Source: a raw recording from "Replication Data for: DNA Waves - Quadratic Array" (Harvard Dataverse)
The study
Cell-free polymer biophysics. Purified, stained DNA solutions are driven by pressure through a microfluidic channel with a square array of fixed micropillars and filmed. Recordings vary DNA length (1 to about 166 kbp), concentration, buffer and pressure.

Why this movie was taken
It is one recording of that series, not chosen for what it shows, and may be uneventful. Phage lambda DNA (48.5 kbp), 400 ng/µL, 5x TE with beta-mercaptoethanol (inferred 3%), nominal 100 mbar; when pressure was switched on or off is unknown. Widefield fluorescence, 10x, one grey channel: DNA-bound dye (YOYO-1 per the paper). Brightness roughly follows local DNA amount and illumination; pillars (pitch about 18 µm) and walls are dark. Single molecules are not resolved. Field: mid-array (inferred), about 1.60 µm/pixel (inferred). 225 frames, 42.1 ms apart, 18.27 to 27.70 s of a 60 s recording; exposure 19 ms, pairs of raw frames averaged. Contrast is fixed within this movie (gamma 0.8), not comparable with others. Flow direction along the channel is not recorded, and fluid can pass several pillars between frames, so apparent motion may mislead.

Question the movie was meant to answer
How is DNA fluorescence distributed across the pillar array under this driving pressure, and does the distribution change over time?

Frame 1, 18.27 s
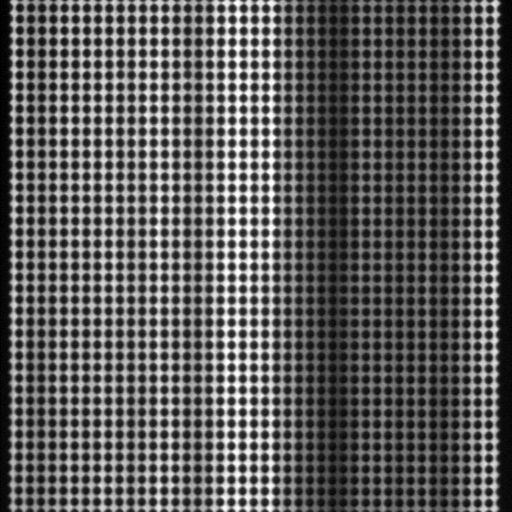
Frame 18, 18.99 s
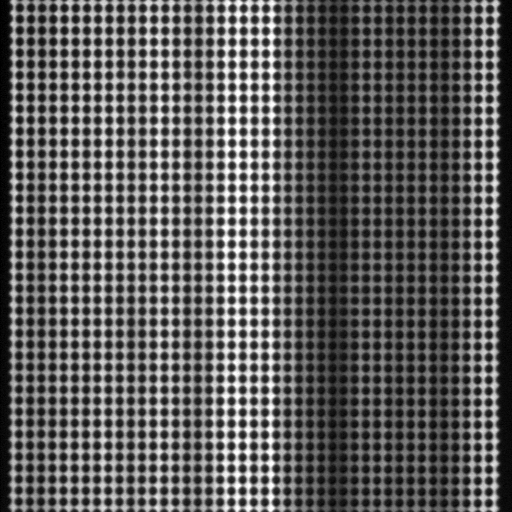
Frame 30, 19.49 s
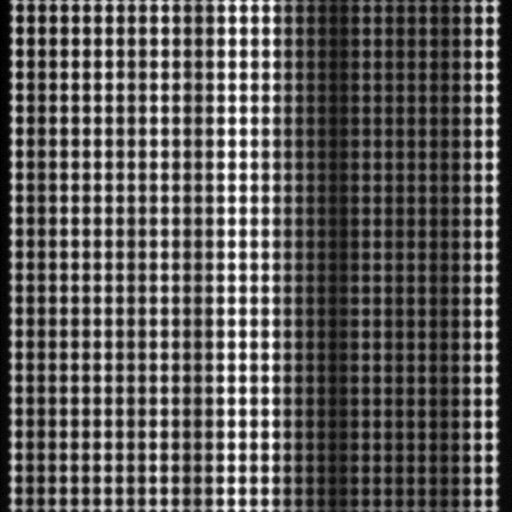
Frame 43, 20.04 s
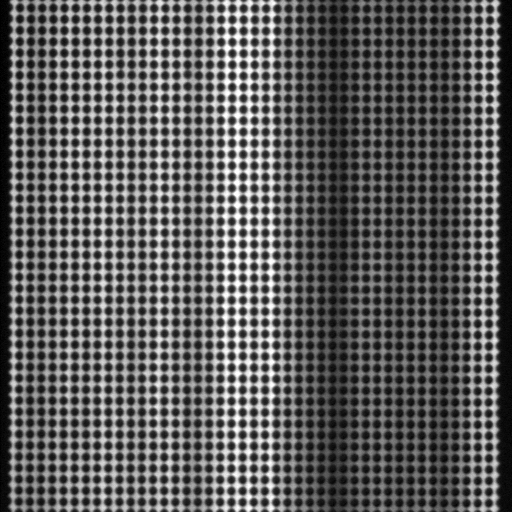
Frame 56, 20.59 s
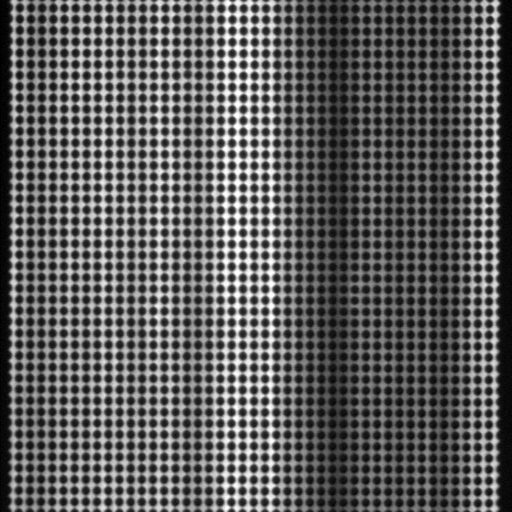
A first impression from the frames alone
The rich-to-depleted profile relaxes sideways while the channel's total DNA signal is nearly conserved. Seen: over 9.4 s the rich lane loses about 8%, the flank corridors gain about 8 to 32% and the depleted core gains about 14%, while total fluorescence falls only about 1.4%. The gain becomes concentrated in the flank's inner corridors, so the profile shifts and broadens rather than rescaling. Known: lambda DNA diffusing at about half a square micrometre per second or less cannot move 90 µm in seconds. Inference: DNA is reallocated between neighbouring streams, probably upstream, by a slowly moving dividing streamline or an unwinding elastic sorting state. An arbitrary change in supply would not need to keep the total so steady.

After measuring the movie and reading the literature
DNA stream profile softens as new fluid arrives
In one film of DNA flowing through tiny pillars, the contrast between a DNA-rich and a DNA-poor stream softens over nine seconds, most likely because differently arranged fluid keeps arriving from upstream rather than because DNA spreads sideways in view, and the total DNA signal is steady no better than chance would give.

What could not be shown comes first. This is one trend in one excerpt; it recurs clearly in 0 of 4 other movies, at 25 mbar contrast even rises, and neither the inlet nor a uniform dye was filmed. The cause upstream is untested.

Concentrated lambda DNA at 100 mbar runs through the pillars as long parallel streams. Over 9.4 s the rich lane loses 8.6%, flank corridors gain 6.5 to 28.7%, the core gains about 9 to 13%, and the total falls 1.5%. The pixels thus confirm the first reader's numbers; stage, focus and saturation are steady. Loss of contrast describes the change better than lateral shift (R2 0.73 against 0.08), though flank contours moved 10-18 um.

The conservation argument does not hold. Rich-lane loss and flank-plus-core gain match to 84-91%, but adding the adjacent lane lowers gain/loss to 0.52, and over the channel it is 0.49. Random smooth profiles with the same spectrum balance as well or better in 75% of draws. Rich lane and flank correlate positively on shorter times (+0.35). A steady total does not separate reallocation from unrelated changes in supply.

Where the drift arises can be tested along the flow. Texture passes from bottom to top at 255 um/s. With texture smoothed and the straight trend removed, slow changes are delayed downstream in 7 of 7 lanes, 80 frames in six; a synthetic simultaneous change on the real texture correctly returned no delay. A straight ramp carries no delay information, so I tested its tilt along the flow: after flat-fielding it has the sign expected of import in 5 of 5 drifting lanes, nearly exactly in the rich lane (-4.0 against -3.9%), while relaxation in view predicts the reverse. Against this, the right-hand region misses its prediction, the outer flank has a shorter delay, the edge step moves at only 123-173 um/s, an earlier lag estimate worked in only 3 of 8 windows, and the tilt depends on the flat field. I put 85% on the drift being mainly imported: 'probably upstream' is supported, 'relaxes sideways' is misleading, and DNA diffusion is beside the point because the fluid is replaced every three to four seconds.

Intensity changes move downstream in 4 of 4 other movies, as flow requires. Nearest in print among papers opened are unsteady lateral positions of concentrated DNA streams (PMC9611613) and inlet-born disturbances carried downstream (PMC10603618), both at higher flow. The source paper could not be read. What remains is a slow, low-pressure single case of a known kind.

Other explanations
1. Sideways relaxation within the field: against, delay at about flow speed and tilt of opposite sign, and the starting fluid has left at least twice over by the end. About 7% as main cause; a minor share is not excluded. The finding's diffusion argument is right but does not bear on the question, since the fluid is renewed.
2. Conserved reallocation between neighbouring streams upstream: for, opposite trends that are 84-91% equal in a chosen pair of regions and a moved flank contour. Against, balance falls to 0.5 when the adjacent lane is included, is no better than random, and on shorter times rich lane and flank correlate at +0.35. About 40% as a contributor.
3. Unrelated changes in supply of separate streams: the finding's objection, that the total would not stay so steady, fails. About 45%.
4. Unwinding elastic sorting state: contrast falls here but rises at 25 mbar; pressure history unknown. 10-15%, untestable here, may overlap with 2 or 3.
5. Lamp, bleaching, focus or stage: pillar phase and sharpness steady, changes of opposite sign in neighbouring lanes, and delay along flow. <3%.

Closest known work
Nearest opened: PMC9611613 (passages; DLD array): lateral position and concentration of a concentrated DNA stream vary in time. Same kind of unsteadiness; differs in being about 1 mm/s, on millisecond scales, in a displaced sample stream.
PMC10603618 (opened; triangular pillars, 400 ug/mL lambda): disturbances attributed to the inlet transition are carried through the array without lateral DNA transport; waves mix side-by-side streams. Same idea of import from upstream; differs in pillar shape and high flow rate.
PMC10893274 (opened; quadratic array, 400 ug/mL lambda in 5x TE): same solution and array type, waves at high flow, no persistent pattern in 30 s averages of the quadratic array; no slow drift of low-pressure lanes in passages read.
PMC6473764 (abstract only): model of stress-induced migration and banding; possible origin of lanes, not of drift.
Left as new: only a seconds-long, single-instance softening of steady lanes at 100 mbar; the unread source paper may contain it.

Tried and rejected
Single-mode fits over x 215-348: lateral shift R2 0.08, overall gain 0.15, diffusion-like 0.16, contrast loss 0.73, shift plus contrast 0.76.
The unfiltered lag scan (best delay 70-80 frames in 8 of 8 windows; whole-width R2 0.47 to 0.94, inner flank only 0.93 to 0.98) mixes texture with drift, so the filtered, detrended scan of a check replaces it as the main evidence. At 25 mbar all 9 windows of a check also preferred positive delay, mostly by little.
The detrended upstream/downstream lag of a check failed in five of eight windows; the minimum-residual lag in a check hit or neared its limit. Lane velocities were too noisy to turn fluorescence into DNA flux, so true flux conservation is untested. Counting edge steps in pillar pitches was dropped.
EXCERPTING: the film is 9.4 of 60 s, so a steady trend may be part of an oscillation or a transient. Depth projection means that vertical redistribution is unseen. Averaging frame pairs (42 ms) and 8-bit gamma coding cannot make a delayed, lane-specific drift; about 0.1% clipped pixels could slightly understate rich-lane loss.

